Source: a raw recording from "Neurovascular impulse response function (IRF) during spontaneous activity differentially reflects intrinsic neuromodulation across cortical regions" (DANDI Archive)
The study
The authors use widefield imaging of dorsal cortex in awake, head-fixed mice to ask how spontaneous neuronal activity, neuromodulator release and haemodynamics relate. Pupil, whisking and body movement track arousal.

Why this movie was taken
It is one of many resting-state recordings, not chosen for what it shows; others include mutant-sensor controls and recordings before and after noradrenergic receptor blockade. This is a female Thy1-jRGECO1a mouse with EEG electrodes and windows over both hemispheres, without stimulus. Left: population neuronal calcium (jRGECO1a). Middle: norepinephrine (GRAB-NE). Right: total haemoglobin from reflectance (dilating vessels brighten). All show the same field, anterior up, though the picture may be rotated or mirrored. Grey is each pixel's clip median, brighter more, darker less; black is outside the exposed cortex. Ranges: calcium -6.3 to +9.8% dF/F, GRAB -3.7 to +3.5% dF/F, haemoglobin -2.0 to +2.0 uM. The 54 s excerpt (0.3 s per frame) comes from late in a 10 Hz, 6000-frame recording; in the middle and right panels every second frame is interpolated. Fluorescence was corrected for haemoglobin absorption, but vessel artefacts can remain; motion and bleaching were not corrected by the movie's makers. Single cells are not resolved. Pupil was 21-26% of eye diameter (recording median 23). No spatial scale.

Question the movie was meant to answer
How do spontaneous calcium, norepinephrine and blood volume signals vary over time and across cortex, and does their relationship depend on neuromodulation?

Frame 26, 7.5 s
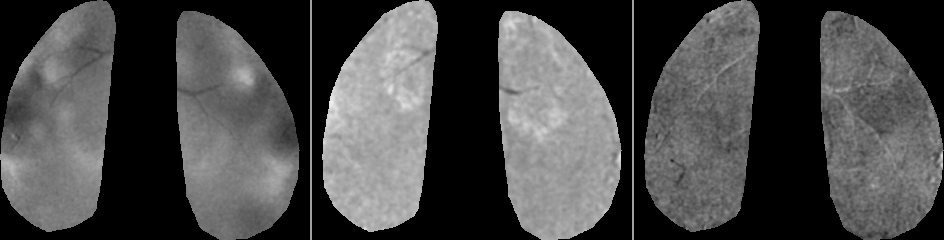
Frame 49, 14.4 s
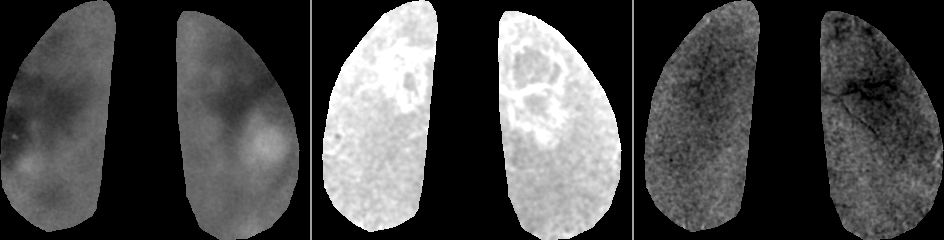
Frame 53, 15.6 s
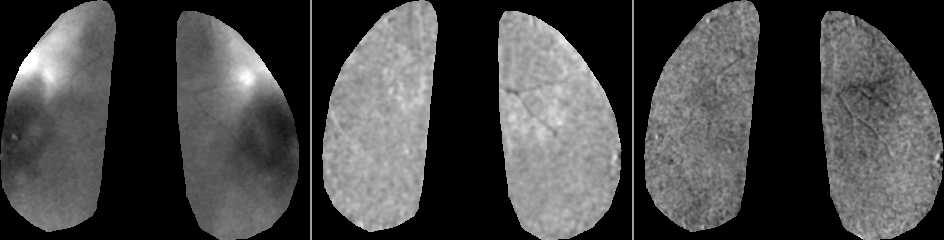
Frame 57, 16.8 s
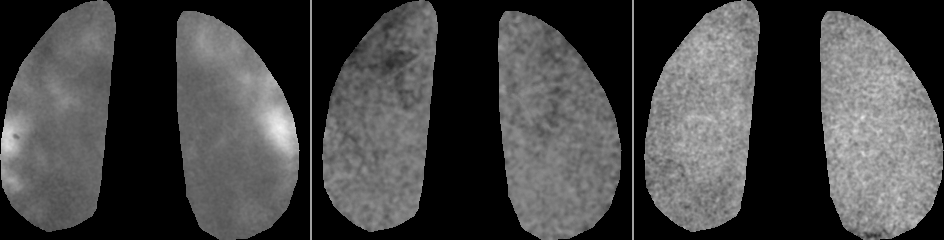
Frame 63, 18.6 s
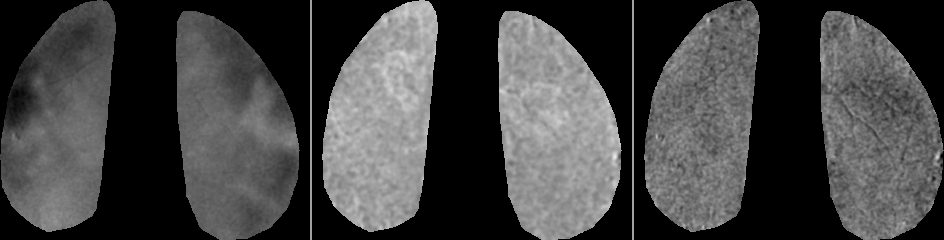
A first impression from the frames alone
The same paired anterolateral sites switch between isolated firing and selective silence while neighbouring lateral cortex bursts. Seen: small paired calcium foci recur at nearly the same place (7.5, 24.6, 36.0, 46.2 s; one-sided at 22.8-23.1 s). Almost the same place, perhaps slightly more medial, is a compact paired trough at 15.3, 19.8, 30.6, 33.0 and 54.0 s. At 15.3, 19.8 and 33.0 s the cortex just lateral to it is active, and on the left the edge is abrupt. The notes describe the foci but not that the troughs overlap them. Inference: this could be a discrete sensorimotor module that competes with lateral cortex through lateral inhibition or alternating thalamic drive, so it acts as an on/off node rather than only a hub. Because the events are paired, a local blemish is unlikely.

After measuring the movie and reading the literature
Paired cortical patch joins or skips neighbouring bursts
In one resting mouse, a small patch at matching places in both brain halves was occasionally active alone or left out of a nearby burst, but it usually rose with its neighbours, so it looks like an ordinary cortical area with a fixed edge and not a switch competing with them.

The test the reader named for this idea came out against it. The patch was supposed to compete with the cortex lateral to it. Instead the two rise and fall together, and still do after the cortex-wide mean is regressed out (r about 0.55 on each side, typical of equally spaced pairs). During the 27 strongest lateral-burst frames the patch averages about +4%, and fails to rise in 3 of 27 on the left and 2 of 27 on the right. Atlas alignment, 10 Hz timing and a sensory map could not be had.

The picture itself is partly right. A small patch sits at matching anterolateral positions in both hemispheres, and its two halves move together (raw r 0.83). Its haemoglobin signal hardly follows its calcium. Counted by one rule, it makes 17 paired bright and 14 paired dark events in the 54 s. Only 2 of the 17 bright events occur with lateral cortex at or below its median on both sides. Only 3 of the 14 dark events coincide with strong lateral activity on both sides, and in those the patch is at the 25th to 75th percentile of its own range. It is skipped, not silenced. Dark footprints are also about two to nearly three times larger than bright ones and lie further medial and posterior, though some 70% of a bright footprint falls within a dark one.

A weak negative relation with more posterior lateral cortex appears only after mean removal, is shared by the anterior network as a whole, does not lower the patch's average level during those bursts, and is not beyond chance in the second recording.

What survives is the abrupt lateral edge. It falls within 2 pixels of one column in 29 of the 30 steepest frames on the left and 28 of 30 on the right, against a median of 12 for rows across the cortex; fluctuations are equally large on its two sides, and correlation across it is unusually low. Its polarity reverses, which a vessel would not explain. It recurs in a second recording of the same mouse (24 and 26 of 30), with a weaker correlation dip on the right. Even so, the two sides usually share sign (97 of 114 and 94 of 104 frames), so this is a soft border.

I infer an ordinary homotopic cortical area that neighbouring bursts include or skip. Slow waves in a quiet, small-pupilled mouse may supply the changing combinations; at 0.3 s per frame that is untested. Median subtraction and local contrast exaggerate the darkness. All this is one mouse; the other bilateral calcium mouse opened showed no matching site. Paired regional motifs are already known (PMC5328594), and the source paper could not be read. Novelty is low.

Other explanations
1. Competition with adjacent lateral cortex (the reader's inference), 0.05. Needed: a negative relation surviving mean removal and a null. It came out positive: +0.55 both sides after regressing out the mean, 53rd percentile of 4,820 equal-distance pairs, circular-shift null about +/-0.15. In the top 27 lateral-burst frames the site averages +4.3/+3.5% and is at or below zero in 3 of 27 and 2 of 27. For it: 3 of 14 troughs with bilateral lateral bursts.
2. Opposition to posterolateral cortex, 0.1. For: r -0.26/-0.27 after mean regression, outside the null. Against: raw +0.07/+0.04; site level unchanged or slightly higher in those bursts (0.59 vs 0.59; 0.68 vs 0.40); anterior cortex shows the same (-0.28/-0.29), so not site-specific and probably helped by mean regression. Second recording -0.16/-0.12, not beyond its null.
3. Travelling slow or drowsy-state waves caught at different phases, 0.3, compatible with the main account. For: small pupil, low movement, sign change within 0.3 s. Untestable here: no EEG, 3.3 Hz sampling.
4. Vessel, haemoglobin, gain or motion artefact, 0.04. Against: bilateral changes of several per cent, reversing step, equal SD across the edge, low haemoglobin correlation. Motion was not corrected or measured.
5. Display effect: median subtraction and local contrast account for much of the word 'silence', not for the local structure.

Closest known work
Nearest opened: PMC5328594, wide-field calcium in anaesthetised and awake mice; spontaneous motifs and bilateral homotopic barrel/motor maps reflecting intracortical projections. Same: paired regional modules in spontaneous activity. Left as new: only the frame-by-frame description of one patch being included or skipped beside a fixed edge, in one mouse.
PMC5648115 (opened): Thy1-GCaMP6 connectivity; homotopic motor correlation and spatially specific awake networks at 0.4-4 Hz; anterior-posterior anticorrelation mainly under anaesthesia. Differs: averaged maps.
PMC8285666 (opened): whisker stimulus in trained mice transiently suppresses orofacial sensorimotor cortex, confirmed by spikes. Differs: task-evoked in expert hit trials; here no specific suppression is shown.
PMC11177117 (opened): similar jRGECO1a two-colour method; no such site in the passages read.
PMC3928052 (alternating regional motifs) and PMC6596702 (cycling macroscale modules): seen as titles in a reference list, attempted, not open. They may already cover the remaining point.

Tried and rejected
Competition with the lateral ring: rejected, positive at zero lag before and after mean removal; at lags to 1.8 s the lowest value was -0.16, left side. Identical bright and dark footprints: rejected. Whisking and movement in 27 two-second bins: r 0.24 and 0.14 raw, 0.10 and 0.08 for contrast, weak. First edge measurement discarded because several medians sat on the mask edge; redone with an eroded, normalised mask.
Could processing make it? Median subtraction makes any below-usual level look dark, and local contrast makes a patch look like a trough whenever its surroundings rise; this produces part of the 'silence'. Taking every third 10 Hz frame can alias fast waves into alternating frames. Spatial smoothing (0.8-1.5 px) cannot create a 29/30 fixed step. The 54 s excerpt limits event counts. Bright and dark frames for the footprint comparison were chosen by contrast; site and ROI positions were set from the same movie; positions in rec_16137773 were hand-picked.
Not run: 10 Hz analysis, atlas alignment, sensory mapping, motion estimation.

